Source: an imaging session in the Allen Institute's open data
# A thin sheet of visual cortex that fires when a picture vanishes

About 200 µm into the primary visual cortex of one mouse, one neuron in five gives a fast burst when a particular picture disappears. Some 40 µm deeper, fewer than one in a hundred does. Deeper again lie large cells that answer the arrival of a picture and identify it more reliably than any above them. Over little more than a tenth of a millimetre, the same patch of cortex treats the same flash in three different ways.

The whole column also switches between two modes. While the mouse stands still, activity rebounds between flashes, and at some depths it rings about four times a second. While the mouse runs, the ringing fades and the cells signal a change of picture more clearly. Yet this mouse reported changes mostly while standing still.

## The circuit and the experiment

The primary visual cortex receives signals from the eyes through the thalamus. In the standard account of rodent sensory cortex, thalamic fibres end most densely in layer 4, which drives layers 2 and 3 above it. A second, weaker band of thalamic input reaches the lower part of layer 5, whose large cells send output to distant parts of the brain.

The mouse was a seven-month-old female whose neurons, excitatory and inhibitory alike, made a calcium indicator concentrated in the cell body. The two classes cannot be told apart here, and most cells should be excitatory. Eight stacked planes, each 400 µm wide and nominally 56 to 311 µm deep, were imaged 10.7 times a second. They held 3,289 cells once likely duplicates were removed. Response sizes below are percentage changes in fluorescence.

The mouse was still in training on a change-detection task. One of eight natural images flashed for 250 ms, followed by 500 ms of grey, over and over. After a variable number of flashes the image changed, and a prompt lick earned 5 µl of water. The hour of task held 4,797 flashes and 300 changes, with no flashes omitted. Five minutes of grey screen came before and after, and a repeated film clip ended the session. The mouse was free to run on a disc. All measurements below come from this one session.

## 1. Offset cells are concentrated at one depth

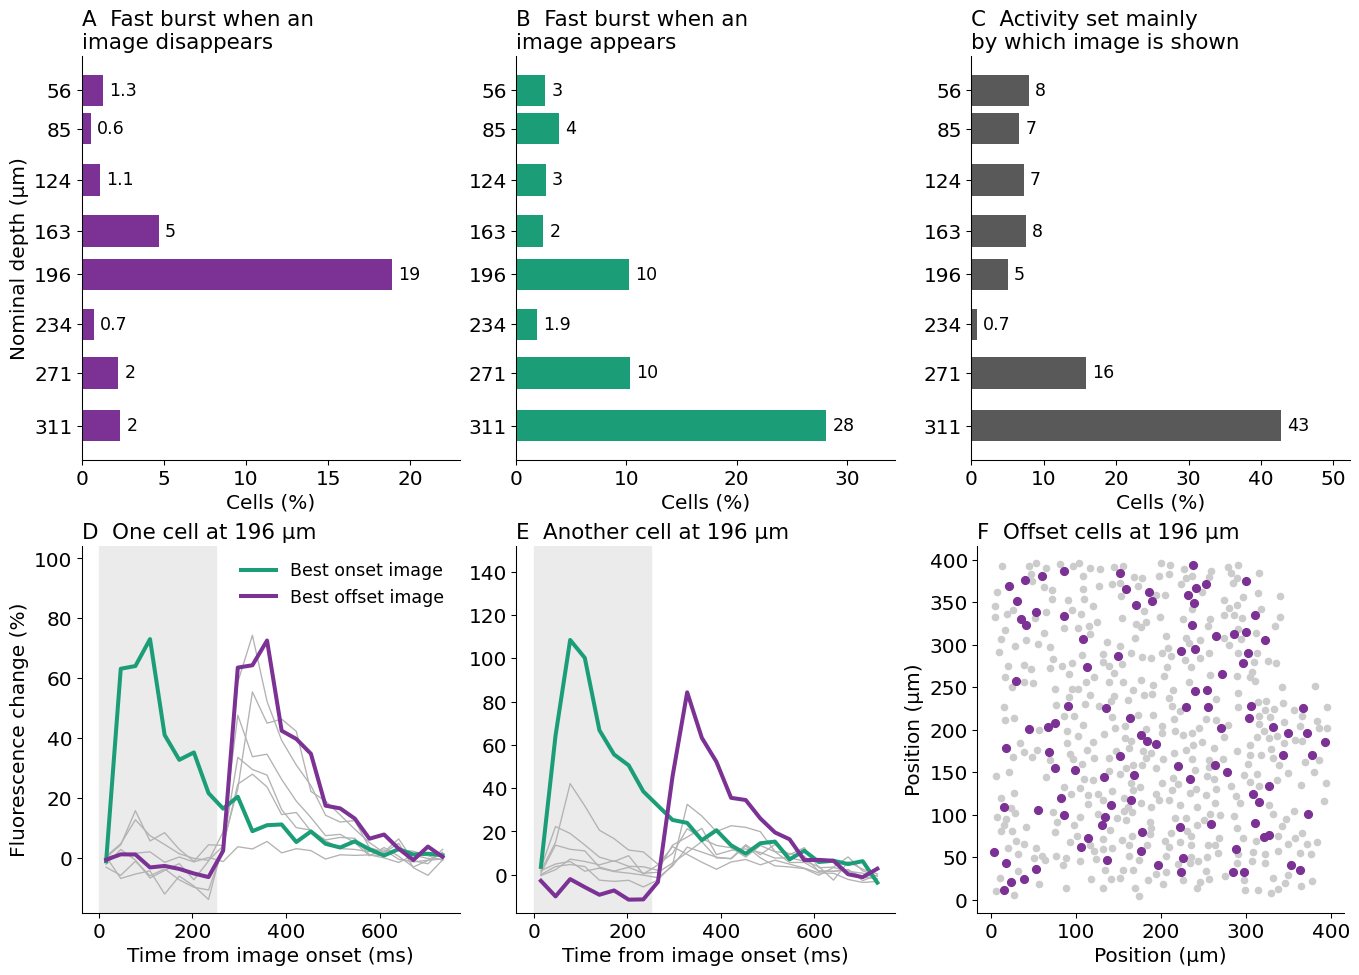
*A–C: share of cells with each property at each depth. D, E: two cells' mean responses to the eight images; shading marks the flash. F: offset cells (purple) among their neighbours.*

An offset cell, as counted here, brightens sharply and reliably within 125 ms of the end of at least one image, both when the mouse runs and when it is still. At 196 µm, 105 of 557 cells did so (19%). The share was 5% one plane up, 0.7% one plane down, and about 2% or less everywhere else. That single plane, the only one to sample the sheet, held two thirds of all offset cells. Counting stillness alone, the peak was less exclusive: 33%, against 13–15% in the two planes above. The offset cells' bursts were large, a median of 33% for the best image, and usually followed just one or two of the eight images. Within the plane the cells were scattered at random.

The same plane also held many cells with an equally fast burst at image onset: 10%, against about 2% in the planes on either side. About thirty cells there had both kinds of burst, and the best image for onset was rarely the best for offset. In nine of ten such cells the two sets of preferences ran in opposite directions, with a median correlation of about −0.35 after allowing for the fading of the first burst. Typically one picture drove the cell by arriving, and a different one drove it by leaving.

This is how a classical simple cell should behave. Such a cell adds up light and dark over a small receptive field, so removing a pattern acts like presenting its negative. A picture of the wrong polarity would hold the cell down and excite it on departure. The cells may be close to their thalamic input, though their receptive fields were not mapped.

The sheet is unlikely to be an imaging artefact. Fully subtracting the glow of the surrounding tissue left 17% offset cells. The plane below had similar brightness and noise, and the plane scanned at the same instant had only a quarter the share. No cell qualified when the traces were shifted in time.

## 2. Below the sheet lie a restless band and a strongly tuned one

Cells at 234 µm were the most active of all on average, but the flashed images rarely dominated their activity. A cell counts as strongly tuned if image identity explains more than half of the variation in its activity from one train of flashes to the next. Only 0.7% of cells at 234 µm met that standard, against 5–8% in the planes above. During running, 18% climbed in activity through the grey gap between flashes, the highest share at any depth.

These cells were far from blind: 85% distinguished the images, and 90% responded repeatably to the film. A typical cell's response varied between images by about 5%, as much as in the deepest plane. But very strong preferences were scarcer, and the signal rode on a background that fluctuated by 13% between trains of the same image, against 5.5% at 311 µm. Inputs unrelated to the picture may weigh more heavily in this band.

Below it the tissue changed visibly. Median cell-body area rose from about 89 µm² to 122–127 µm², a size matched only by the sparse cells of the top plane. Strongly tuned cells made up 16% at 271 µm and 43% at 311 µm, and 28% of the deepest cells had a fast onset burst. Offset bursts remained rare. The contrast between 234 and 311 µm held within running alone (4% against 52% strongly tuned) and within stillness alone (0.4% against 32%). Lower measurement noise may help the deepest plane, but the plane at 85 µm was equally quiet and had only 7%.

The sequence of small fast cells, a restless band and then large fast cells resembles layer 4, upper layer 5 and lower layer 5, with the two fast tiers matching the two bands of thalamic input. That assignment is a guess, and the depths argue against it. Other imaging work places layer 4 near 350 µm and counts 150–250 µm as layer 2/3 (O'Herron and colleagues, 2020). Either this cortex was thin or compressed under its window, or the nominal depths are too small, or layer 2/3 has sharper subdivisions than is usually assumed. Anatomy would decide.

## 3. Repetition weakens the upper cells most and spares offset bursts

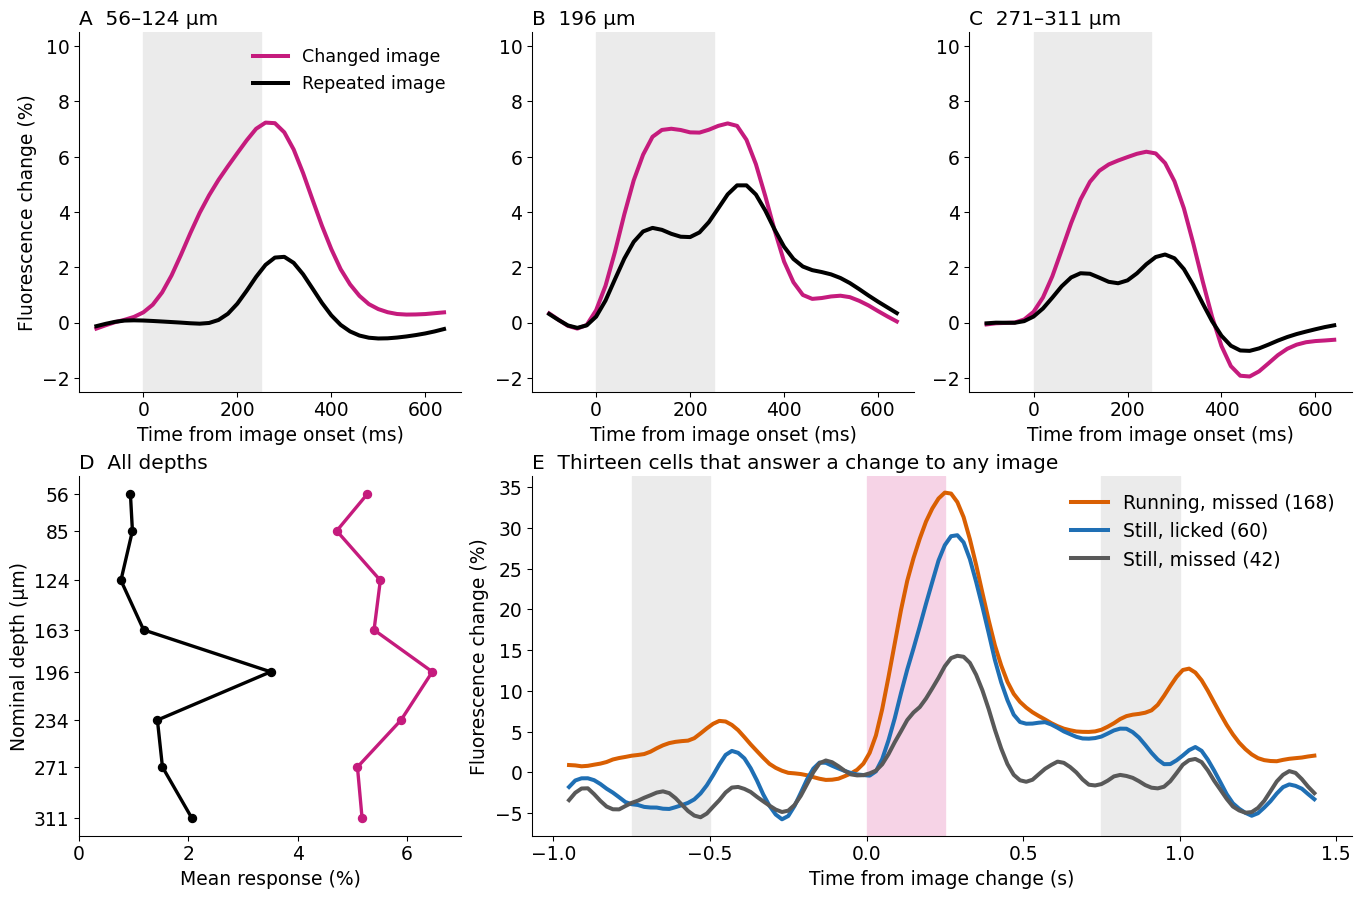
*A–D: mean responses to changed (pink) and repeated (black) images during running. E: the thirteen general change detectors, with the number of changes in brackets; the pink band marks the new image.*

Visual cortex is known to respond more to a changed image than to a repeated one. Here the size of that contrast depended on depth. During running, cells in the top three planes responded to a new image with a mean rise of 5.3%. One repeat cut this to 1.4%, and later repeats gave 0.8%. The remainder came late: the average trace stayed flat for the first 150 ms of a repeated flash, then rose to a third of the peak reached after a change.

At 196 µm the response fell only by half, from 6.5% to 3.4%. Onset bursts there were 1.5 times larger for a change than for a repeat, much like those in the two deepest planes (1.6). The same ratio was 2.3 in onset cells above the sheet. Offset bursts did not weaken at all and were, if anything, slightly larger after repeats.

The sheet therefore keeps reporting each flash, while the cells above give more weight to a picture that is different. Every depth carried the change to some degree, with an extra response of three to five percentage points. Modelling of this task has shown that synapses which weaken with use can supply the needed memory of the previous image (Hu and colleagues, 2021). If the sheet is the input stage, some of this weakening, or an equivalent build-up of inhibition, is already present there, and more is added on the way up.

Thirteen cells, the extreme end of a continuum, gave a clear extra response to a change to any of the eight images. They rose by 22% for changes and under 3% for repeats. Eight lay in the top three planes and none in the sheet. Cells picked this way from half the trials nearly always preferred changes in the other half, and unchanged flashes yielded no such cells. They might be inhibitory neurons that pool input from many differently tuned, adapting neighbours.

These cells needed neither licking nor reward, since they rose by 26% for changes that the running mouse missed. In the still mouse, however, they rose by 19% when it licked and only 9% when it missed. Their gain may follow arousal, which could be high both during running and during attentive stillness.

## 4. In stillness the flashes set off a 4 Hz rhythm

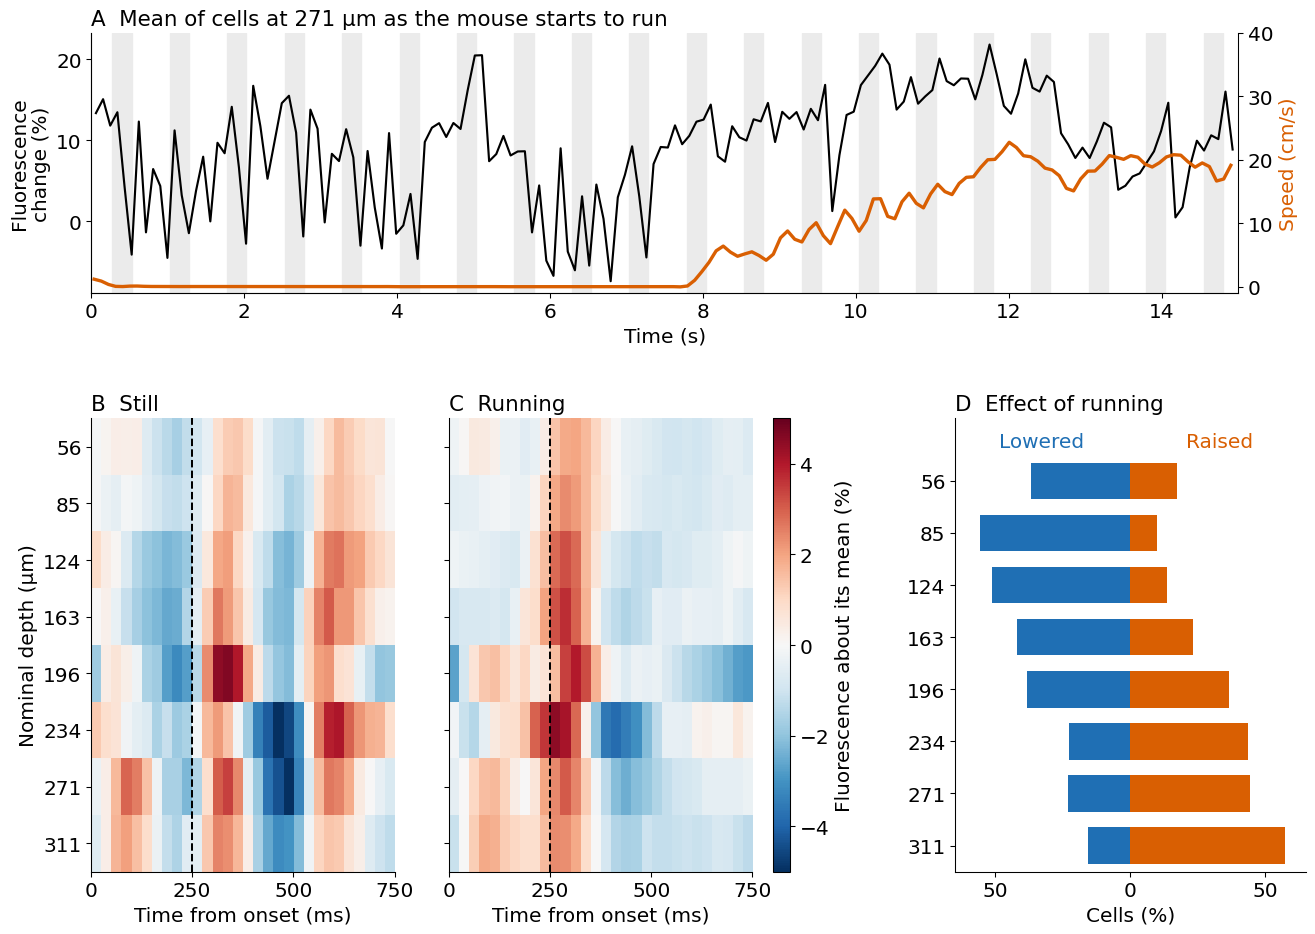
*A: an example stretch; grey bars are flashes. B, C: mean activity through one cycle of a repeated image, which ends at the dashed line. D: share of cells whose activity running lowered or raised.*

When the mouse stood still, each flash cycle contained up to three waves of activity, peaking near 90, 330 and 590 ms. The first two follow the onset and offset of the image. The third arrives after a deep trough, when the screen has been blank for a third of a second. The second and third waves appeared with nearly the same timing at all depths. The first was clear only in the sheet and the two deepest planes, where the three together formed an even 4 Hz rhythm.

About 35% of cells followed the rhythm reliably, from 13% at 85 µm to 65% at 271 µm, and no cell reliably took the opposite phase. Its amplitude in the population average was 1.7% in stillness and 0.65% during running. A slow walk of 2–4 cm/s already removed most of the difference. The rhythm was present in every quarter of the hour, and on flashes with no licking and no movement of the disc. Subtracting the surrounding glow halved it but preserved the contrast between the two states.

The flashes are needed. In stillness in front of a grey screen, power at 3–5 Hz was one ninth as large and had no clear peak. Because the flash lasts exactly one 4 Hz period and the cycle exactly three, the stimulus may be imposing the frequency on a circuit that is merely prone to rebound.

Electrical recordings have found visually evoked 3–5 Hz oscillations in mouse visual cortex. Some studies tie them to the loop between cortex and thalamus, although their origin is disputed (discussed by White and colleagues, 2026). Familiar stimuli promote similar oscillations (Gao, Lim and Chubykin, 2021). The ringing here may be the same phenomenon, perhaps with each volley followed by widespread inhibition and a rebound. One session cannot show whether training produced it.

## 5. Running shifts activity from the top of the column to the bottom

Running did not raise all cells together. At 85 µm it lowered the activity of 56% of cells and raised that of 10%. At 311 µm the proportions were reversed, with 16% lowered and 57% raised. The balance tipped at about the depth of the offset sheet. This gradient remained after allowing for the image shown, time in the session and the surrounding glow. The loss near the top fell mainly in the gap between flashes, where running removed the rebound.

The deep increase was strongest with flashes on the screen. In the two deepest planes, running raised mean fluorescence by about three percentage points during the task. In front of a grey screen, it lowered fluorescence there by about two points before the task and raised it by about one afterwards. Running may thus change how the deep cells respond to flashes more than it excites them directly, though the grey periods held only a few bouts of running.

Thirty-eight cells tracked running closely, most of them on the grey screen too. Twenty-seven lay in the three deepest planes. As a group they behaved more like switches than speedometers, completing most of their rise by 4–8 cm/s. Arousal signals acting through inhibitory neurons are a plausible cause of both effects. Pupil size was not available, so arousal and movement cannot be separated.

## 6. The change signal is clearest during running, when the mouse rarely licks

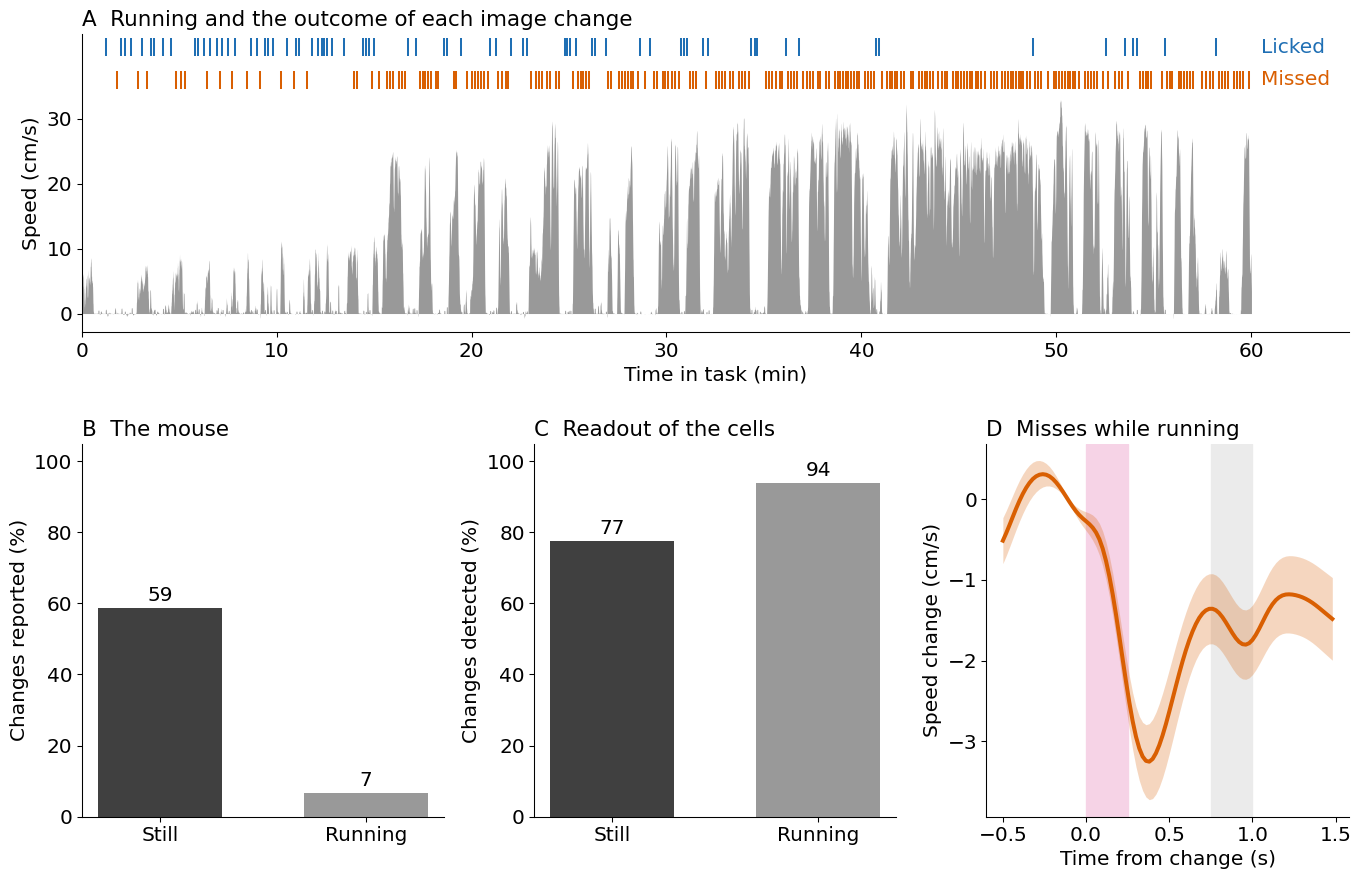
*A: speed and outcomes over the hour. B, C: changes reported by the mouse and detected from its cells. D: speed around changes missed while running, with standard error; pink marks the new image.*

The mouse reported only 74 of 295 scored changes. It caught 59% of those that came while it was still and 7% of those that came while it ran. Licks to unchanged images were much rarer, 9% and 2% respectively. The mouse ran more and licked less as the hour went on, but that trend does not account for the gap, which appeared in every quarter. In the second quarter, for example, it caught 17 of 29 changes while still and 3 of 44 while running.

The cells showed the reverse. A weighted sum of their activity during the flash, tested on trials not used to set the weights, detected 94% of changes during running and 77% during stillness, with 6% and 10% false detections. It picked out 157 of the 168 changes that the running mouse missed. The mean extra response to a change was about the same in both states, so the advantage probably comes from a steadier background.

The information even reached the legs. After those missed changes the mouse slowed by an average of 3 cm/s, from about 20, within 350 ms. The preceding flash caused no such slowing. Four of the eight images produced most of the effect, nearly 6 cm/s against 1 cm/s for the rest. At least some of these misses therefore look like failures to act on a detected change, presumably decided outside this circuit.

Two results limit the story. In the still mouse, ringing just before a change did not predict the outcome: the hit rate stayed near 59% whether it was weak, middling or strong. And changes missed in stillness had a weaker cortical signal than those caught, with only about two thirds detected by the weighted sum. For the population as a whole, that difference was not reliable once image and time in the session were taken into account.

## 7. Strong preferences last the hour and form almost no map

Of 451 cells that were strongly tuned in the first third of the task, 87% had the same favourite image in the last third, where chance would give about one in eight. A readout of the population built from the first 15 minutes named the image on 99.7% of flashes in the last 15.

Weaker preferences were looser. Across all cells, 54% kept their favourite between the two halves of the task, compared with 65% between interleaved sets of trials. Only 40% kept it between stillness and running, whereas 92% of strongly tuned cells did. Since the mouse ran more later on, some of the apparent drift probably reflects its state. Strong sensory input presumably fixes a cell's preference, while weak input is easily reordered by the activity around it.

Sideways position said little about preference. For cells in different planes, which share little stray light, the correlation between image preferences was close to zero, and only 0.02 higher within 50 µm of lateral distance than beyond 250 µm. That difference exceeded shuffled positions but is tiny, and may reflect only the gradual shift of receptive fields across the cortex. Near neighbours shared a favourite image 13% of the time, essentially chance. In this patch of cortex, position hardly predicted which picture a cell preferred, while depth strongly shaped when it fired, how much it adapted and what running did to it.

